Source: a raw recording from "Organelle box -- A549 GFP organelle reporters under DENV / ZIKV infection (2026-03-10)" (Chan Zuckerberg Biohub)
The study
Live A549 human lung adenocarcinoma cells, each well carrying one GFP-tagged organelle marker, are imaged in 3D every 6 h on a spinning-disk confocal in uninfected, Dengue-virus and Zika-virus wells, to build a collection of organelle images under infection.

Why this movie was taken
It is one of 8 Dengue fields with this marker, all from well C1; the marker was also filmed in Zika (D1) and uninfected (A1, B1) wells. Nobody chose it for what it shows. Left: GFP-tagged NPM1, a nucleolus marker, as a maximum projection that may not span the full cell depth; gamma 0.7, fixed contrast, brightest parts can saturate. Right: label-free phase, one plane. No channel reports which cells are infected. Four frames, at 0, 6, 12 and 18 h after the first; filming began a few hours after virus was added (exact time and dose not given). 0.353 µm per pixel; fluorescence is reduced in size. No bleaching, drift or focus correction. Cells can move, divide or detach unseen between frames; fields may overlap and are not independent replicates.

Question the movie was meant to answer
Do the NPM1 signal, nuclei, and cell shape or number change over 18 h in a Dengue-virus well, and if so, how?

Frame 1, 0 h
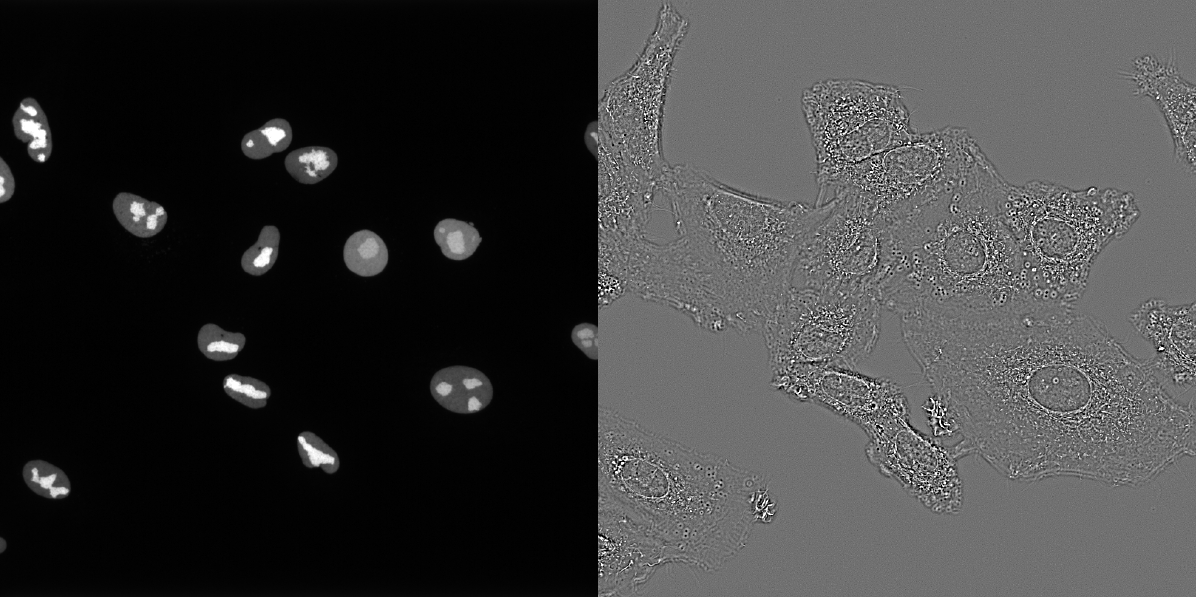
These A549 lung cells carry GFP on NPM1, an abundant protein of the nucleolus, where ribosomal RNA is made and assembled into ribosomal subunits. NPM1 forms pentamers that bind rRNA and basic proteins, helping condense the nucleolus's outer granular layer while exchanging with a nucleoplasmic pool. In other work, stress or blocked rRNA synthesis rounds nucleoli and releases NPM1 into the nucleoplasm. Dengue copies its RNA on ER membranes, yet its capsid and NS5 proteins can enter nuclei, so the experiment asks whether infection disturbs this compartment.

A few hours after virus addition, the cells look like spread, attached interphase cells: phase shows intact nuclei and granular cytoplasm, with no clearly rounded mitotic cell. In most nuclei NPM1 is concentrated in lobed or bar-shaped nucleoli above a weak nucleoplasmic pool, as expected of active nucleoli, though saturation may hide differences among them. A few nuclei, including that of a very large, flat cell, have dimmer, more compact nucleoli, and in two of them the nucleoplasm is relatively bright, so NPM1 is less concentrated there. One of these nuclei also has a small bump on its edge. Variable expression, ploidy or stress could explain this; without an infection marker, it cannot be assigned to dengue.

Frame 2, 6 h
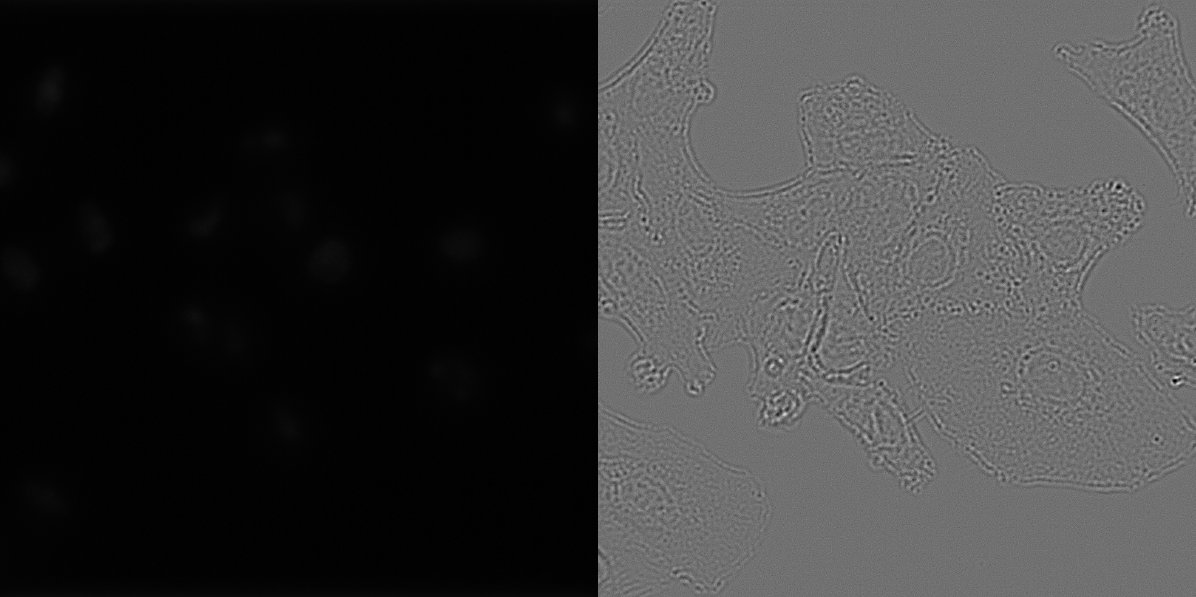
The cells stay alive-looking and attached while they crawl and rearrange, but this time point cannot tell us what NPM1 did. Every nucleus has faded to a blur a few percent as bright as before, and phase has lost its fine granularity too, so missed focus is the likeliest cause. Neither bleaching nor NPM1 loss would blur phase. Other fields of this well also dim at 6 h, though less, while three uninfected fields stay sharp, so focus probably slipped across the well.

About 16 faint nuclei are visible, as at the start, arguing against widespread nuclear loss. One of the two neighbouring nuclei at the top of the cluster has moved about 17 µm down and away, leaving a single faint nucleus there. In phase, the very large flat cell still spreads beside the cluster with its nucleus intact, while a neighbour has advanced in from the field's edge. One cell within the cluster now has steep, narrow borders, probably because it is squeezed between neighbours. Knobby protrusions at several cell tips could be retracting edges or ruffles. Ordinary A549 motility can explain these changes; nothing here identifies a dengue effect.

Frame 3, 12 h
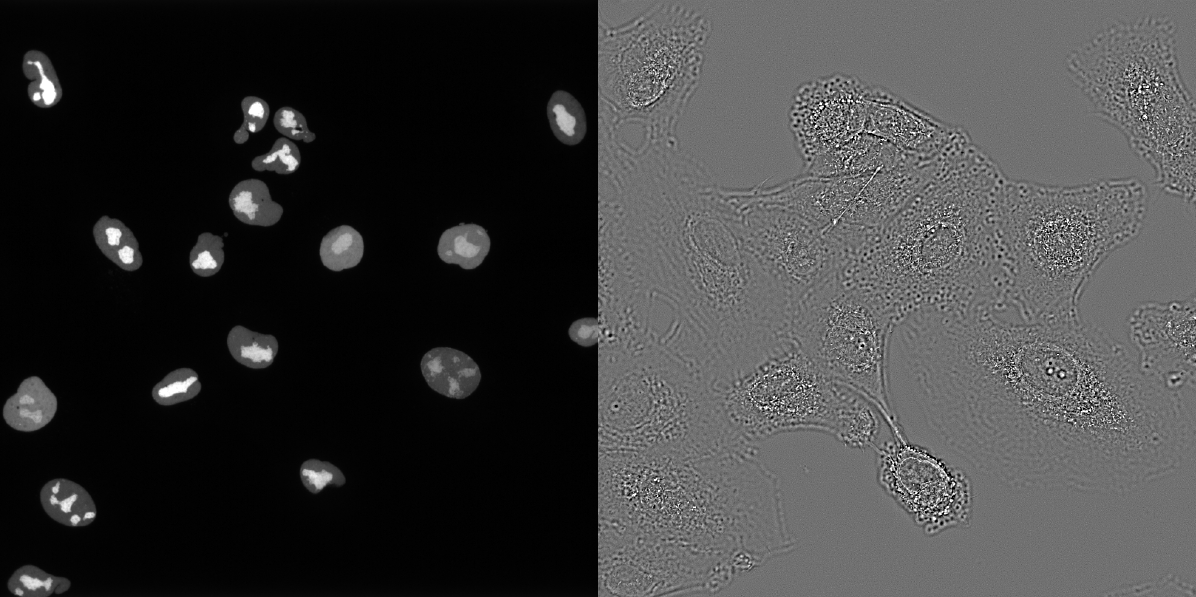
The large flat cell is taking its nucleoli apart. At 0 h it held three compact, smooth bodies; now NPM1 lies in ragged patches about 40% dimmer, among fine specks and along a thin rim at the nuclear edge, although the nucleus is sharply focused and unchanged in size. Mitotic cells disassemble nucleoli and move NPM1 onto chromosome surfaces (PMC4032110), so this may be entry into prophase; stress, which sends NPM1 into the nucleoplasm (PMC5133708), is the alternative, though the nucleoplasm has not brightened.

Elsewhere NPM1 again fills bright, irregular nucleoli, near its starting level, so the 6 h fade was optical. The two cells with rounded nuclei, dim nucleoli and bright nucleoplasm persist, and a third such nucleus, larger, has appeared near the field's edge.

Three small budded nuclei crowd the top of the cluster, where one was evident at 6 h; each is about two-thirds the area of the bilobed nucleus there at 0 h. Division, nuclear splitting or arrival could explain them. The buds hold NPM1 at about nucleoplasmic level without large nucleoli, and no NPM1 fills the cytoplasm, so these envelopes probably remain sealed. Lobed nuclei also occur in uninfected fields, so shape alone does not identify dengue. Below, a compact cell stays joined to the cluster by thin strands, probably stretched as its neighbour moved some 25 µm away.

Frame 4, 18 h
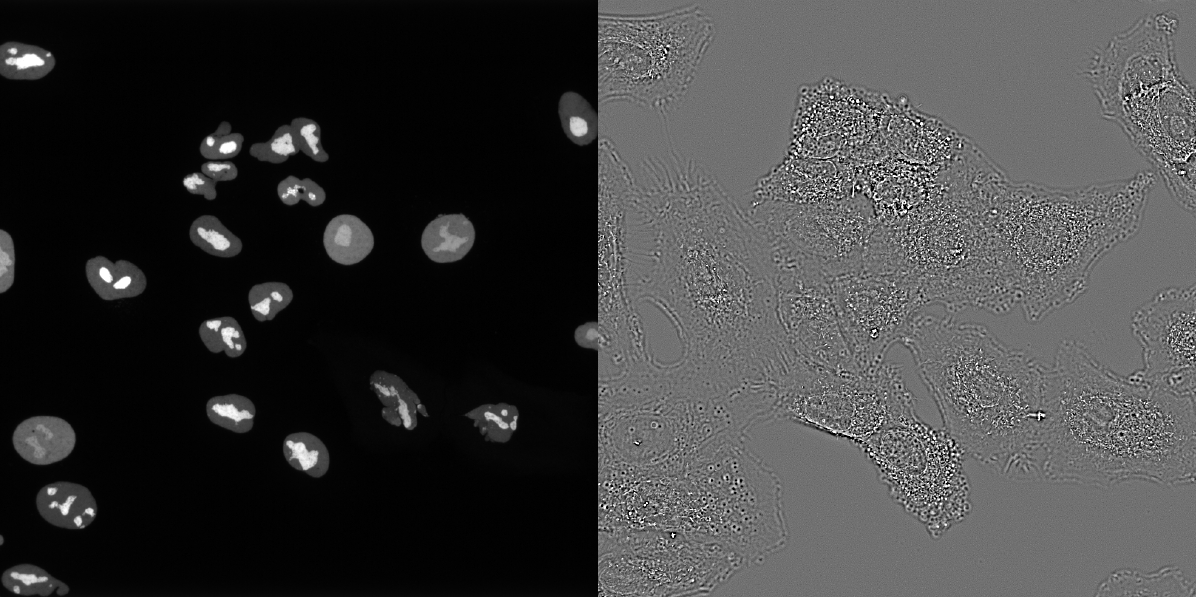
The large flat cell has very probably divided, which fits the loosened nucleoli it showed at 12 h. Two smaller, well-spread cells lie in its place, each with one nucleus, joined at a small dense dot that could be a midbody remnant. A faint NPM1 haze fills the cytoplasm of these two cells alone, so they are probably recent daughters still re-importing it. Uninfected fields contain similar hazy pairs, one with ragged nuclei, so the haze needs no infection. Both nuclei here are ragged with small outlying fragments, so faulty chromosome segregation or a leaky envelope could add to it.

Visible nuclei rise from about 18 to 23 or 24. Where three crowded nuclei lay, there are about six, but phase borders seem to outline fewer cells. Division, nuclear splitting or movement from below could explain this; none has a cytoplasmic haze, so any divisions there were probably less recent. Several remain lobed, and one is dumbbell-shaped with fragmented nucleoli around a hole. The cell that trailed strands has rejoined the cluster.

Elsewhere nucleoli stay intact. The dim-nucleolus pair persists with nuclei about 10–25% larger, while the large pale nucleus near the field's edge has lost still more nucleolar contrast. This field shows continued growth without general nucleolar breakdown. Lobed nuclei are also common in two of three uninfected fields, so they cannot be assigned to dengue.

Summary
NPM1 condenses in the nucleolar granular layer, where ribosomal subunits are assembled, while exchanging with a nucleoplasmic pool. At 0 h most of these A549 cells concentrate NPM1 in irregular nucleoli; a few have dimmer nucleoli, some with relatively bright nucleoplasm. The 6 h NPM1 signal is uninterpretable because focus was lost, although phase still shows attached, shifting cells. By 12 h NPM1 is back near its starting level, so it had not been lost generally.

One cell does change its nucleoli. By 12 h the large flat cell's nucleoli have frayed and dimmed by about 40%, and by 18 h two adjoining cells with ragged nuclei and faint cytoplasmic NPM1 occupy its place. The likeliest reading is nucleolar disassembly at mitotic entry, then division and re-import. Budded nuclei become conspicuous from 12 h, but a bilobed nucleus in the upper cluster and an edge bump elsewhere were present at 0 h. Visible nuclei number about 16, 18 and 24 at 0, 12 and 18 h, through probable division plus arrivals, with some nuclear splitting possible. Most cells keep nucleoli and attachment throughout.

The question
This movie answers the descriptive question partly, and the dengue question not at all. At 0, 12 and 18 h NPM1 remains mainly nucleolar, with no general release into nucleoplasm or cytoplasm; saturation and the projection could hide smaller changes. Clearly indented or budded nuclei, counting touching ones together, go from none of 12 whole outlines at 0 h to 6 of 17 at 18 h. Uninfected fields at 18 h range from 1 of 16 to 6 of 21, and two other Dengue fields show 6 of 20 and 11 of 19, so this field lies close to the uninfected range. Dim nucleoli in bright nucleoplasm and hazy daughter pairs also occur without virus. Cells crawl and change outline, and the count rises without obvious widespread death. Infection could be absent, early or compatible with all this; more fields and a per-cell infection marker are needed.

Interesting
1. The upper cluster goes from one faint nucleus at 6 h to three small, budded nuclei at 12 h and about six at 18 h, while phase borders seem to enclose fewer cells. Division, including multipolar division, multinucleation, nuclear splitting or migration are possible. Confidence is low. Membrane, DNA and lamin labels with 10-minute imaging would distinguish them.

2. The large cell's nucleoli loosen at 12 h, before its probable division. Division is fairly certain; that 12 h caught prophase is a guess, since a transient stress could look alike. The daughters' haze is probably normal re-import, as uninfected pairs show it too; their ragged nuclei could reflect missegregation. Following chromosomes and an NLS reporter through mitosis would test this.

3. Two neighbouring cells keep rounded nuclei, dim nucleoli and bright nucleoplasm at 0, 12 and 18 h, while their nuclei enlarge by roughly 20–40%. Persistence seems fairly sure, assuming identities held. Similar nuclei in two of three uninfected fields argue that dengue is not required; low rRNA synthesis, cell-cycle arrest or altered NPM1 binding remain possible. EU labelling of new rRNA, with p21, total NPM1 and dengue-antigen staining, would separate these.

